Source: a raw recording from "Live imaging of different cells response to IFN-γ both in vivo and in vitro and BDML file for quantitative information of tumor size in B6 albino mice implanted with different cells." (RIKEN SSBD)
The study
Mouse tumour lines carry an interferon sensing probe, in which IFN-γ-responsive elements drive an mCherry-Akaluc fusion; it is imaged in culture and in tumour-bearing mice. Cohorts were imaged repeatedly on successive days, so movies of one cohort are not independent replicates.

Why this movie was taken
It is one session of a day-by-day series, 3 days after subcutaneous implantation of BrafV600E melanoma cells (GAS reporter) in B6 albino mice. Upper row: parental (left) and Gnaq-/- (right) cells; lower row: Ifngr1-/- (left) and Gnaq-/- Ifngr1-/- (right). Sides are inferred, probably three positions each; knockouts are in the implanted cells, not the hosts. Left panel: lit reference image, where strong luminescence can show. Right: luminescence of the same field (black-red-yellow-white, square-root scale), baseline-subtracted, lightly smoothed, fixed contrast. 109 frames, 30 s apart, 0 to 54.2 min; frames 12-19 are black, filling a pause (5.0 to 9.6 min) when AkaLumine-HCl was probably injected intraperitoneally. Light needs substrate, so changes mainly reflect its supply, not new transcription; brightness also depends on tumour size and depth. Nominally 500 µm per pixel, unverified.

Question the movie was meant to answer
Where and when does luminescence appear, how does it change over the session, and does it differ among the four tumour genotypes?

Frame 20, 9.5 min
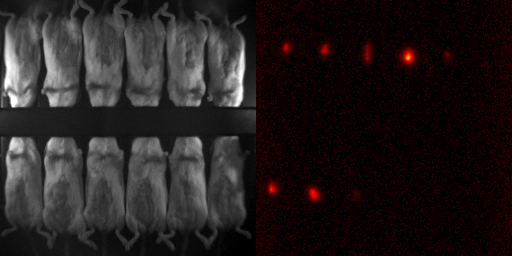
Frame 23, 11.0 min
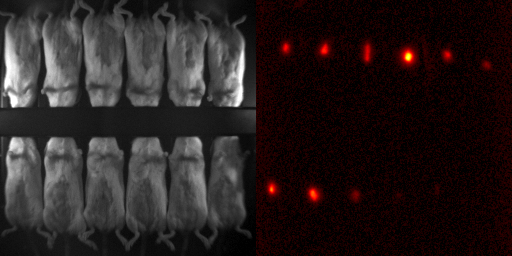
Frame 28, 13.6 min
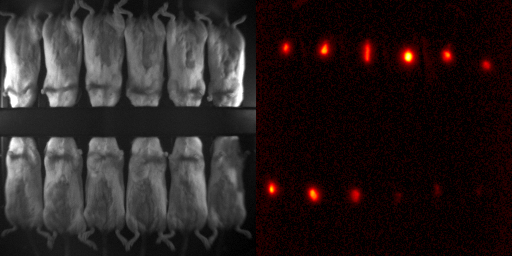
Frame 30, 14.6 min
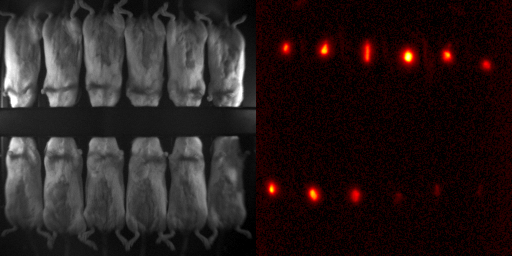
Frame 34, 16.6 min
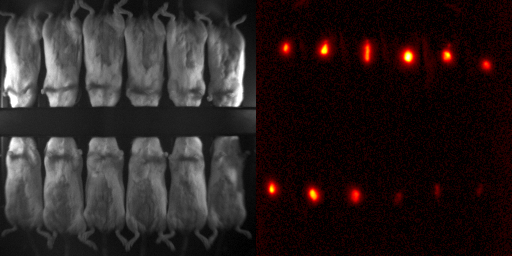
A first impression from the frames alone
Double-knockout tumours are far dimmer although neither single loss clearly lowers the light. Seen: all three double-knockout foci stay faint. By the notes' measurements, their group mean is 20 to 30 times below each other group from 26.6 min on, while the other three groups overlap. They crest and fade like the rest, so late AkaLumine cannot explain most of the gap. Inference: loss of Gαq and of the IFN-γ receptor could combine, through poorer survival by day 3 or through loss of two partly redundant inputs to the reporter. Differences between clones in reporter integration, cell number or engraftment are at least as likely. Sides are inferred, and there are probably three mice per group.

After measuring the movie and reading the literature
Double-knockout tumours glow far less than others
In one cohort three days after implantation, all three tumours presumed to lack both Gαq and the interferon-gamma receptor glowed about 20 times less than the other groups, but the authors already plotted these four lines and reported a lower reference signal in the double-knockout cells by day 7, so the light alone does not show how interferon signalling changed.

The tests that would decide the cause, reporter per living cell, tumour mass, culture baseline and independent clones at day 3, cannot be run on these movies. What follows is therefore a confirmed difference with an untested cause.

In July day 3 all three tumours presumed to lack both Gαq and the IFN-γ receptor are dimmer than all nine others. After frame 54 they are 18 to 21 times below each other group's mean, or 22 to 25 times if the colour scale is decoded differently. They crest and fade within the range of the others, though they rise later than most. Disc size does not change the gap. The projection to an 8-bit square-root display could alter its size, but scaling bright tumours down 20-fold and clipping them lost at most 16% of the light. The raw counts and original baseline step were not available.

The order repeats in five of five four-genotype sessions, from only two cohorts. Its size does not: about 3.3-fold in May on day 3, where the groups almost touch, and about 90- to 218-fold in July on day 7. The other half of the claim, that neither single loss lowers the light, holds on day 3 in both cohorts but not on May day 5, where single knockouts are dimmer than parental in 17 of 18 mouse pairs. Non-additivity is then within error. That speaks against a general genetic interaction.

The methods match PMC10511040, which I opened. Its Fig. 4A plots the light of these four lines from day 3 to day 7. The text says Gnaq-/- tumours are markedly brighter than double knockouts, while neither single loss differs significantly from parental. I could not see the figure. The authors name tumour volume as a confounder. At day 7 they found both a lower constitutive reference signal and a low reporter ratio in the double-knockout cells, and suggest that cytokines other than IFN-γ act on the reporter.

I infer that a difference of this derived line or of living cell number, with loss of IFN-γ input, is the most likely cause at day 3. The fact that receptor loss alone did not dim tumours then, and the spread between cohorts, favour it. The low per-cell ratio at day 7 shows that cell number alone is not enough. Redundant inputs, early clearance and a wrong side assignment remain open. What is left as new is only the day-3 fold size, its spread, and an untested non-additivity, so the score is low.

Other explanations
1. Partly redundant inputs to the reporter (IFN-γ plus another Gαq-dependent route), about 15%. For: day-3 non-additivity in both cohorts (-1.25 ± 0.21; -0.51 ± 0.22); the paper found higher GAS activity in Ifngr1-/- than DKO by flow cytometry and suggests other cytokines. Against: May day 5 non-additivity is within error (-0.19 ± 0.26), and both single losses are dimmer there. Needs independent clones and rescue: not run.
2. Early immune clearance of DKO cells, about 12%. For: July gap widens from day 3 to day 7; the paper links Gαq loss to an immune-active tumour. Against: Gnaq-/- alone is not dimmer on day 3; no cell counts; silencing or growth of the other tumours would also widen the gap. Needs cell counts and immune depletion: not run.
3. Position, optics or substrate delivery, about 3%. Against: upper-right mice in the same columns are bright; on July day 9 an Ifngr1-/- mouse at one of the DKO places is as bright as one of its two neighbours (peak 28.8 against 26.5 and 146.8), one place of three. For: DKO rises later than most, and the place is the same in both cohorts.
4. Wrong side assignment, about 5%. The paper's order of brightness fits the inferred layout, but the layout is unproven.

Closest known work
PMC10511040, opened. Same: same reporter and four lines, DKO much dimmer than Gnaq-/-, neither single loss significantly different from parental, plotted from day 3. Differs: tests at day 7; day-3 size and interaction between losses not discussed. Left as new: only the day-3 fold size, its spread between cohorts, and the untested non-additivity. Konishi et al. 2021, Cancer Res (cited there, no PMC id found, not opened): Gαq-PGE2 immune evasion in this melanoma. PMC6917608 (opening seen in a check, not opened): CRISPR screen on NK-derived IFN-γ and resistance to NK cells, other cells.

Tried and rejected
Saturation (30 pixels, one bright mouse; works against the gap). Repeated frames: none outside the black pause in 5 movies. Display floor: bright tumours scaled down 20x and clipped by up to 0.0005 (bg mean 0.0006) kept 84-94%, so the floor cannot make an 18x gap; this covers clipping, not the unknown original baseline step. Colour-scale choice changes size (18-21x or 22-25x), not order. Late-window ratios overstate the Ifngr1-/- deficit on July day 7, so peaks were used. Brightness was not compared between days. Not rejected: line differences, tumour mass, wrong sides. Three searches for a Gnaq/IFN-γ link and two on clearance found no other report of this combination.

Corrected from my first version: ratio range per frame, the wording 'not the cause' without noting the later half-rise, and the strength of the day-9 position control.

